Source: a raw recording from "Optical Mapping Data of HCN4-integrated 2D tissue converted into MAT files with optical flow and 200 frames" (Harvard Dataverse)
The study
The deposit holds 25 high-speed optical mapping recordings of cultured 2D cardiac tissue described as HCN4-integrated (HCN4 is a pacemaker channel), with computed optical flow (not shown here). The project README lists neonatal rat ventricular cardiomyocytes and calcium imaging; both are inferred to apply here.

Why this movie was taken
It is one of the collection, not chosen for what it shows. File-name code 1 is undocumented (perhaps dish or camera position); most movies sharing a code appear to be repeats of one tissue. Single grey panel: the authors' normalised signal, brighter meaning higher intracellular calcium (inferred). It shows change over time, not anatomy or single cells. The baseline was removed, apparently by a temporal high-pass filter, so darkening after a bright phase and slow recovery may be artefacts; dark grey may be resting tissue or no tissue. A 3 x 3 pixel spatial filter is listed. 300 frames, each the mean of 2 stored frames (201-800 of 4000); 164 x 164 px enlarged 2x; fixed contrast -0.4 to 1.0. Frame rate, times, pixel size, indicator, HCN4 cell location and any pacing or drug are unknown.

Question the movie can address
Does the calcium signal change across the field, and if so where, when and in what pattern?

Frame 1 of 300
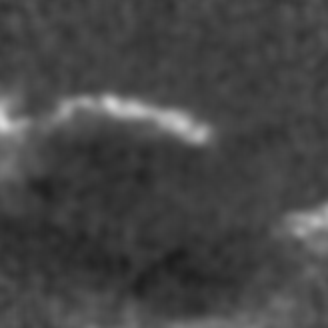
The tissue is a cultured sheet of heart muscle cells, probably neonatal rat ventricular cardiomyocytes. In such sheets, an action potential opens L-type calcium channels, the entering calcium triggers release from the sarcoplasmic reticulum through ryanodine receptors, and SERCA and the sodium-calcium exchanger then clear it. Gap junctions pass the excitation to neighbouring cells, so calcium rises as a travelling wave, followed by a refractory zone that cannot fire at once. HCN4 carries the inward "funny" current that drives pacemaker depolarisation, so cells carrying it could make the sheet fire spontaneously. The recording can show where calcium rises begin, how they spread and whether they repeat.

Activity is already under way and uneven: calcium is high along a narrow, curved band of cells that ends freely inside the sheet, and in separate patches at two opposite borders, while most of the field is low. The band is sharp on its outer, convex side and fades on its concave side, as expected of a front advancing outward with recovering tissue behind. Its free end might be a wave break, where re-entry can form, or simply the limit of excitable tissue. One frame cannot give direction, and the darker areas may be refractory cells or a product of baseline filtering.

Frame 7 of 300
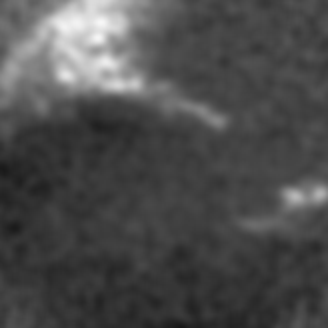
The sheet is conducting at two very different speeds. Excitation from one side border swept quickly through the resting tissue on the convex side of the curved band and reached the adjacent border, while calcium at its starting edge was already falling. That is a travelling wave with recovery behind it. The band itself only crept outward, breaking briefly into brighter patches. This supports the earlier reading of an outward-moving front, and the border patch has now merged with one end of it.

Because the fast wave fired tissue just ahead of the band, those cells were excitable. The band's slowness therefore probably reflects weak local coupling, or too little current to excite the cells ahead, perhaps in incompletely recovered tissue. The wave did not enter the concave side, consistent with refractoriness there, though poor excitability could also explain it. The free end persists and shows no curling yet. At the opposite border, a second small front also advances slowly, its inner tail fading.

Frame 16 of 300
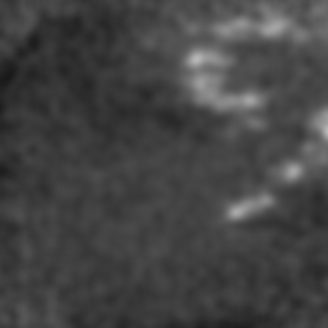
The fast wave has stalled. Its front ran on toward the middle of the sheet, then slowed sharply, while the calcium behind it decayed and has not yet risen again. A wave's width is roughly its speed times the calcium transient's duration, so slowing alone could turn the broad wave into the thin, broken front now seen. The centre of the front lags while its two arms press ahead and partly enclose a quiet pocket. An inward-curving front normally speeds up, because current converges on the cells ahead, so this lag suggests patchy coupling, low excitability or incomplete recovery there.

The small front at the opposite border is swinging toward the same pocket. Its border end travels far while its inner end barely moves and persists, correcting my impression that it was dying out. This looks like pivoting around a wave break, as in early re-entry, but no full turn is visible. The rest of the sheet stays quiet.

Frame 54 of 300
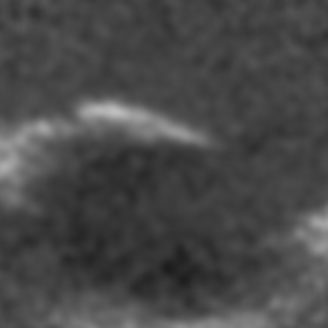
The activity has probably re-entered: a front surviving in one small region re-excited much of the sheet without an obvious new focus. Calcium rose through the quiet pocket and soon fell, but the inner end of the small front forked and pushed into the resting centre, opening into an arc with two free ends. That end did not stay a fixed pivot, as I had suggested.

The arc's tip crossed nearly half the field to a side border in about 18 frames, while its flanks at first crept at roughly a third of that speed. The tip was also the most curved part, and a convex front should conduct more slowly because its current spreads into more cells ahead (PMC3817246). Directional coupling, perhaps along aligned cells, therefore probably favours that axis. The lower flank then broadened and accelerated away from the territory of the earlier fast wave, reaching two borders, while one end swung round toward the border where the small front began. The arm facing that territory only creeps, again suggesting weak coupling or low excitability.

This restores much of the opening arrangement: a curved band ending freely, with activity at opposite borders. Two ends favour figure-of-eight re-entry, but repeated pacemaker firing remains possible until another cycle follows the same path.

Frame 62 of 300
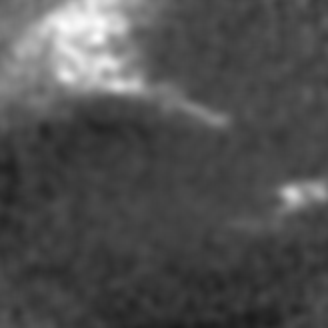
The sheet is repeating its cycle: roughly 55 frames after the first fast wave, a second has taken much the same path. Calcium at the side border never disappeared: the end of the slow band reaching that border dimmed at about frame 55, then calcium rose strongly at its leading edge by frames 56-58. It swept through resting tissue to the adjacent border. The rest of the band crept on, broke into beads as the sweep began, and was then largely absorbed by it. The beading suggests conduction hopping between better-coupled patches; breakthrough probably occurred where enough active cells met excitable, well-coupled tissue. The cells near the border are already recovering.

This meets the test I set and strengthens re-entry, and the unbroken border activity argues against an independent pacemaker there, though input from outside the field could still contribute. The wave again stopped short of the concave side; those cells had fired recently, so refractoriness is now the likelier reason than permanent inexcitability. The free end drifted slightly outward without curling. At the opposite border, the small front again swings while its inner tail lingers and fades, as before.

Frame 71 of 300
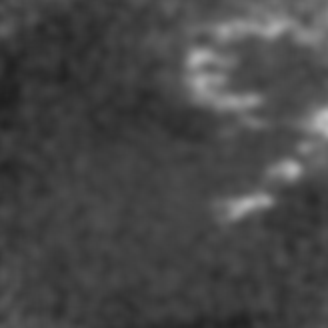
The fast wave has stalled again at the rim of the same pocket, about 55 frames after it first did so. From about frame 65 its centre slowed to a quarter of its earlier speed or less while calcium behind it decayed, leaving a thin, broken front that only now edges inward. The upper arm ran on toward the far border, and the lower arm merged with the old band, so they nearly surround the resting cells. Repeating the stall so precisely favours a fixed feature, such as sparse coupling or low excitability, although a stable circuit could reproduce the same incomplete recovery each cycle.

The small front's border end swept quickly toward the pocket as its inner end stayed nearly in place, again like pivoting. That inner end dimmed but then strengthened and crept inward, so it was not simply fading as I last described. Neighbouring patches probably sustain it by re-exciting one another. The band's free end briefly hooked and fragmented, without making a turn. Together these steps reproduce the first cycle and further support re-entry, but do not exclude a regular pacemaker.

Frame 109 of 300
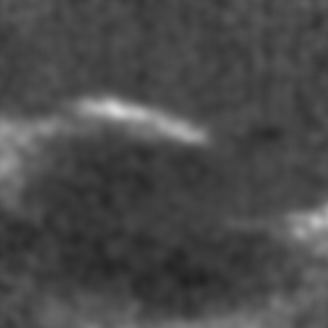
The sheet has completed another round, and excitation never went out: after the surrounded pocket filled with calcium and recovered, the only obvious activity left was the small front's forked inner end. That remnant opened into an arc and re-excited the resting tissue, as it did about 55 frames earlier. An isolated pacemaker at that spot would more likely show a quiet gap before each beat, so this strengthens re-entry through a narrow, slow path. The trigger at the side border is still unresolved.

The arc's lower arm widened and swept to the borders, and its trailing end swung round to where the small front starts. The upper arm only crept, and its stretch nearest the pocket broke up and faded. The cells just beyond that stretch fired with the fast wave about 25 frames earlier, whereas each calcium rise lasts only about five frames, so refractoriness can explain the failure only if electrical recovery lags well behind calcium. Weak coupling remains as likely. The free end later lengthened again, but by recruiting a neighbouring strip just beyond the faded one, entered from the band's side.

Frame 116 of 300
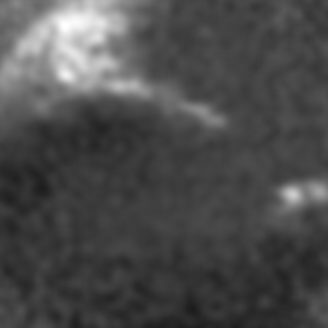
The sheet has launched its third fast wave, about 54 frames after the second, and this round hints at its source. The side border already held diffusely raised calcium where the arc's upper arm, now the slow band, meets that border, and the strong new rise grew from the edge of that patch facing the resting tissue. The band's own border end could therefore have become the fast wave, closing a circuit through this half of the sheet. A border pacemaker or a wave from outside the field could still fire there.

The wave swept to the adjacent border, its starting edge already recovering, and merged with the rest of the band, which had again broken into beads. Its uneven calcium, and a small spot that stayed low as the wave passed around it, suggest fixed patches of poorly excitable or non-muscle cells. The concave side stayed quiet, probably refractory after its recent firing. The band's free end crept outward without curling, and the small front's border end advanced again as its inner tail faded.

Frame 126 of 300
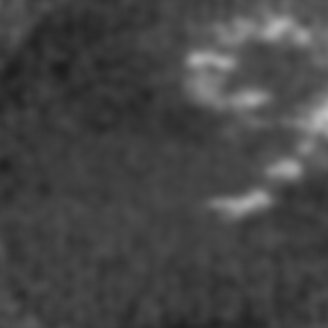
The third fast wave has stalled at the same pocket, 55 frames after the second did. Its front sped toward mid-sheet, then barely advanced from about frame 119 while calcium behind it fell within a few frames, leaving a thin, beaded rim. Three such stalls favour a fixed weak spot in coupling or excitability, though a stable circuit could also repeat the same incomplete recovery.

Excitation now closes around the pocket. The upper arm runs over it toward the far border, while the small front's border end swings up to meet the lower arm, with only a faint strand of raised calcium between them. Colliding fronts should extinguish each other, since each runs into refractory cells.

The small front's inner end can escape because it faces resting tissue. It crept steadily inward and strengthened as the front broke into separate patches, so "pivot" understates its motion. It is probably the remnant that will re-excite the sheet, but that has not happened yet.

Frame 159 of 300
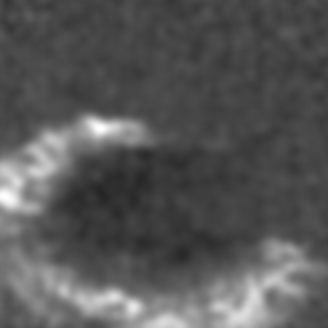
The sheet has re-excited itself for a third time, and the predicted remnant did it. As the enclosed pocket filled with calcium and recovered, the small front's inner end forked. By frame 137 it was the only obvious activity left, opening into an arc toward resting tissue. A third launch without a visible quiet gap again favours re-entry over an isolated pacemaker.

The arc's tip ran several times faster than its flanks, stretching it into a long, narrow shape, as in the first launch. The repeat supports directional coupling, perhaps from aligned cells, though local differences in excitability or recovery could do the same.

From about frame 150 the lower arm thickened and accelerated to the borders, and its trailing end swung toward the small front's starting border. The upper arm's pocket-side stretch faded to a trace. The cells beyond it had last fired about 25 frames before, less than half a cycle, so incomplete recovery is possible there, but a line of weak coupling would look the same. The next fast wave has not started.

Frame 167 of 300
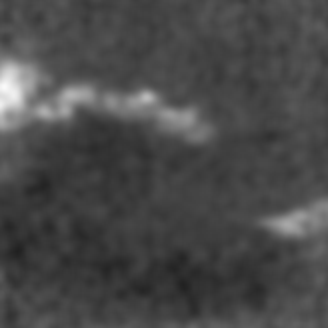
The sheet is igniting its fourth fast wave, and this time the trigger can be followed. The arc split on reaching the side border, and the border end of its upper arm never went out: it moved along the border toward resting tissue, dimmed around frames 162-164, then rose strongly at its leading edge by frame 166. That continuity favours slow conduction into better-coupled or more excitable cells over an independent border pacemaker, although input from outside the field could still contribute. The fast sweep itself has not yet begun.

Behind it, the lower arm's territory has recovered. Its trailing end ran along the opposite border and survived as the small front, whose inner tip now extends inward. Both halves of the circuit therefore descend from one parent arc, the upper arm seeding the fast wave and the lower arm the small front.

The upper arm's free end lengthened along the pocket side, but through a strip just beyond the one that had faded. Those strip cells did not light when the arm first drew level with them, about 15 frames earlier, so the wave probably came round the end of a line of poor conduction, whether weakly coupled or incompletely recovered. The band still creeps outward and is breaking into beads, consistent with patchy coupling.

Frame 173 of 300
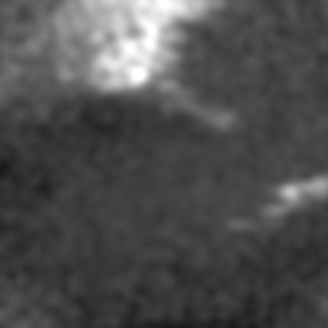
The fourth fast wave is now under way, about 55 frames after the third, so the border trigger I followed did lead to a full sweep. Calcium rose through the resting tissue on the band's convex side, reaching the adjacent border by about frame 171, while cells at the starting border had largely recovered by frame 173. The wave took over the band's beads one after another from the border inward. The surviving free end crept outward several times more slowly, thinning without curling.

The wave's flank stops sharply along the line the band had just reached. The band excited the concave-side cells shortly before, so they are probably still refractory, and the band's own wake is steering the faster wave. A small spot again stayed low as excitation passed around it, consistent with a fixed patch of poorly excitable or non-muscle cells.

Meanwhile, the small front broke into stepped patches: its border end advanced toward the pocket while its inner tip reached farther inward but dimmed.

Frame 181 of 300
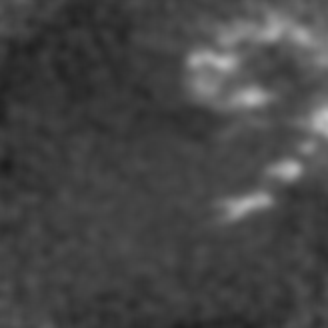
The fourth fast wave has come close to failing at the rim of the same pocket, again about 55 frames after its predecessor. Its centre nearly stopped from frame 174 and the broad calcium signal behind it fell away, then separate beads along the front brightened at frames 177-178. That order suggests cells just past the weak zone charge slowly and fire late, as expected when few gap junctions deliver current. By frame 180 the front pushed short parallel fingers into the pocket, so conduction probably follows better-coupled strands, perhaps aligned cells.

The upper arm meanwhile ran over the pocket toward the far border. The band's end became the wave's lower arm, while its small hooked tip detached and faded without turning.

Excitation now nearly encloses the pocket, as the small front's border end has climbed toward the upper arm. Its inner tip, dim through frame 178, has strengthened and faces resting tissue, so delayed local firing probably sustains this remnant. It has not yet relaunched.

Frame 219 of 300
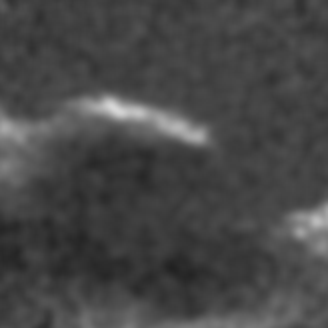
The remnant has re-excited the sheet for a fourth time, again about 55 frames after the previous launch. As the pocket filled with calcium, the small front's inner end forked by frame 187; by frame 194 it was the only obvious activity left, opening toward resting tissue. Its tip ran ahead at a fairly steady pace, while the lower arm crept, then thickened and accelerated to the borders between frames 206 and 213, probably on reaching better-coupled or more excitable cells.

Each calcium rise lasts only about five frames of the 55-frame cycle, so most cells spend much of each cycle at low calcium. That suggests a wide excitable gap, which would help re-entry persist, although calcium only approximates electrical recovery.

The upper arm's pocket-side end failed by frame 213, and the free end then lengthened by frame 219 through a strip of cells just beyond the faded one. Those cells had already rested for nearly 40 frames when the arm first drew level with them, so refractoriness is a weak reason for their delay; a line of poor coupling that the wave rounds from its end fits better. Calcium where the upper arm meets the side border and patches at the opposite border again set the stage for both fronts, but the fifth fast wave has not started.

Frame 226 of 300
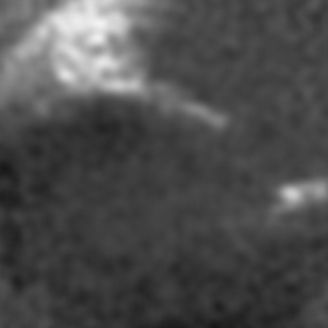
The sheet has fired its fifth fast wave, again about 55 frames after the last, so the circuit remains stable. Calcium at the side border never disappeared before it rose strongly at its leading edge at frames 220-221, again favouring continuous slow conduction into more excitable cells over an independent border pacemaker. The band's nearby end also strengthened toward that patch, with the gap filled by frame 223, so both may have helped trigger the sweep. The wave reached the adjacent border by about frame 225 while its starting edge recovered, and stopped along the band's wake, again consistent with refractoriness there.

Stripes of high calcium within the wave, and fine parallel streaks ahead of it, suggest preferred conduction along aligned cells. The surviving band crept outward in steps: new beads brightened ahead as older strands faded, as expected if current crosses weak junctions with a delay.

At the opposite border, the small front split into two strands. The inward one had nearly faded by frame 226, while the strand nearer the pocket strengthened at its inner end.

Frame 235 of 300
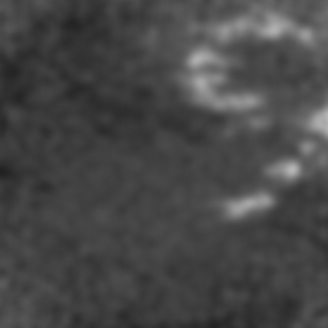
The fifth fast wave has nearly failed at the rim of the same pocket, 55 frames after the fourth. From about frame 229 its centre barely advanced while calcium behind it fell, then beads along the rim brightened at frames 232-233 and pushed short parallel fingers inward by frame 235. Even this late firing repeats on the same schedule, so fixed weak coupling, bridged by a few better-coupled strands, probably shapes the stall, although incomplete recovery could add to it.

The upper arm ran over the pocket toward the far border and the band's end became its lower arm, while the small hooked tip detached and dimmed without turning.

The small front's border end climbed toward the upper arm, stretching the front into separate patches. Its inner strand dimmed around frame 231, then strengthened as it crept inward toward resting tissue. Slow steps like these probably lengthen the circuit time, letting cells ahead recover and helping re-entry fit within the sheet. The remnant has not yet relaunched.

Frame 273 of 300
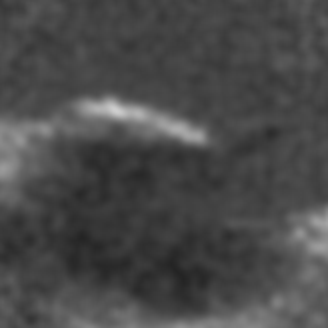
The sheet has re-excited itself for a fifth time, and the same small remnant launched the wave, about 55 frames after the fourth. As the pocket filled with calcium, the small front's inner end forked by frame 241. By frame 248 it was the only obvious activity left, opening toward resting tissue. Again no quiet gap precedes the launch, so re-entry explains it better than an isolated HCN4-driven focus. In other cardiac tissue, re-entry faster than a pacemaker's own rate can suppress it.

The tip ran fairly steadily to the side border, while the lower arm at least doubled its pace and thickened after frame 260. The upper arm's pocket-side end broke off and faded by frame 267. By frame 273 the free end had lengthened again, several times faster than the arm crept outward, but through a strip beside the faded cells rather than through them. Fast spread along the strip and failure across it suggest coupling that is good lengthwise and poor crosswise, as in aligned heart cells, where resistance is higher across the fibres than along them (PMC4217357).

Calcium remains where the upper arm meets the side border and has risen at the opposite one, but the sixth fast wave has not started.

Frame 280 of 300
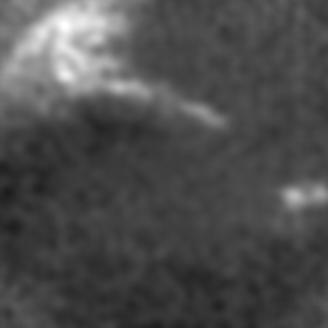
The sheet has fired its sixth fast wave, again about 55 frames after the last, so neither the route nor the timing has drifted noticeably. Calcium never left the side border, then rose strongly at the very edge of the field by frames 274-275, while the gap to the band's nearby end was still only faintly active. This weakens my suggestion that the band helps trigger the sweep: border excitation, perhaps including a path just outside the field, probably fires it, and the band joins later.

The wave reached the adjacent border by about frame 280 as its starting edge recovered. Streaks ran ahead of it, and the same small spot stayed low as excitation passed, again suggesting aligned strands and a fixed poorly excitable patch. The band broke into beads, which the wave absorbed from the border inward, while its free end crept outward without curling. The concave side stayed quiet, as expected if refractory.

The small front split again: its inward strand had nearly faded by frame 280, while the pocket-side strand strengthened at its inner end.

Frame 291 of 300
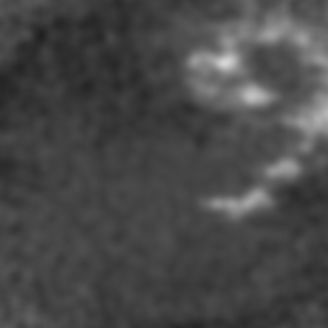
The sixth fast wave has nearly failed at the same pocket rim, on the same schedule. Its centre barely advanced from about frame 284 while calcium behind it fell. Separate beads then fired along the rim by frame 287, joined into a curved front by frame 289 and pushed inward by frame 291, again suggesting slow charging across weak junctions. The upper arm has reached the far border, so excitation now almost rings the still-resting pocket. Fronts closing in from all sides should collide and die there.

The small front's inner tip dimmed through frames 284-287, then strengthened and crept toward resting tissue, with quiet cells still separating it from the fast wave. The small front therefore holds the shared central path before the fast wave has crossed the pocket. The lower arm's trailing end, small front and remnant could probably sustain re-entry alone, and the fast wave may be a follower branch that returns too late to lead. The relaunch is not yet visible.

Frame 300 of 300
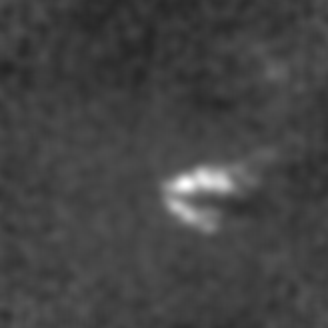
The remnant is relaunching the sheet as the recording ends, on the usual 54-55-frame schedule. The fronts closed the resting pocket by frames 293-295, and calcium there had almost gone by frame 299, as expected when colliding waves meet refractory cells. A chain of beads joined the small front to that activity at frames 293-294, so my separation of the two was only temporary. The chain then faded while the inner end stayed active, which still favours the fast wave being a follower.

The inner tip barely moved at frames 294-297 while a side branch grew, then pushed on as calcium rose strongly. Active cells probably needed time to gather enough current to excite the resting tissue. The two arms now diverge around cells that had just fired and are recovering.

Five full rounds and the start of a sixth, without a quiet gap, best fit stable figure-of-eight re-entry: in each round, excitation turned through a whole cycle in opposite directions around two short lines of very weak signal, sharing the slow path between them. HCN4's role remains untested: its cells are not mapped, and no pacemaker focus is evident.

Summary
This cultured heart muscle sheet, probably neonatal rat ventricular cells, carries excitation from cell to cell, presumably through gap junctions, and each firing cell briefly raises its calcium, for about five frames. The sheet repeated one pattern every 54-55 frames, for about five and a half cycles. A fast wave grew from one side border (about frames 1-7, 57-62, 111-116, 166-173, 220-226 and 274-280), crossed resting tissue and stopped along the wake of a slowly creeping band. It then slowed sharply at the rim of a resting pocket (around frames 16, 71, 126, 181, 235 and 287). Excitation closed over the pocket and died there, probably by collision.

Meanwhile, a small front from the opposite border crept inward, forked and re-excited the resting tissue (about frames 28-54, 82-109, 137-159, 192-219 and 246-273, starting again by 300). The resulting arc split in two. The end of its upper arm moved along the side border without going out and became the next fast wave; its lower arm swung round to seed the next small front. Excitation thus turned in opposite directions around two short lines of very weak signal, sharing the slow path between them. Activity never went fully quiet, so figure-of-eight re-entry through slow, patchily coupled tissue is the best explanation.

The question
The movie clearly shows that calcium changes across the field, and where, when and in what order. It rises as travelling fronts, not all at once: a fast sweep from the side border (frames 167-173 and 226), a slowing at the pocket and its encirclement (frames 71, 181 and 287-295), then relaunch from the small remnant (frames 137, 194, 248 and 300). Frames 1 and 165, three cycles apart, show nearly the same arrangement.

The cause is answered only partly. Continuous activity and a full turn around each line favour re-entry, and three other recordings with the same file-name code show a single rotating wave without quiet gaps. Paths or pacing outside the field cannot be excluded. Speeds and rate in real units, and any role of HCN4, are not answered.

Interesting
1. The fast wave slows to a quarter of its speed or less at one rim in every cycle, then separate beads fire, push parallel fingers inward and conduction speeds up again inside the pocket (frames 177-181, 232-235, 287-291). This could mean a strip of sparse coupling bridged by aligned strands. I am fairly confident that conduction is locally impaired, less so why. Connexin-43 and alignment staining, plus slower pacing to remove incomplete recovery, would test it.

2. The small remnant may sustain the rhythm, with the fast wave only following: the small front reaches the shared path several frames before the fast wave arrives, and its tip stayed active when links to the pocket faded (frames 294-300). Both loops complete a turn, so confidence is moderate to low. Blocking or optogenetically silencing each path separately should show which one stops the cycle.

3. The upper arm fades along one line, and about 15 frames later a neighbouring strip just beyond it lights up from the band's side (frames 213-219, 267-273). The strip had rested for nearly 40 frames when the arm first came level, so this looks more like a line of poor crosswise coupling that the wave rounds than like refractoriness alone. Confidence is moderate, because calcium and filtering reflect recovery only indirectly. Simultaneous voltage mapping with timed test stimuli on both sides of the line would separate the two.

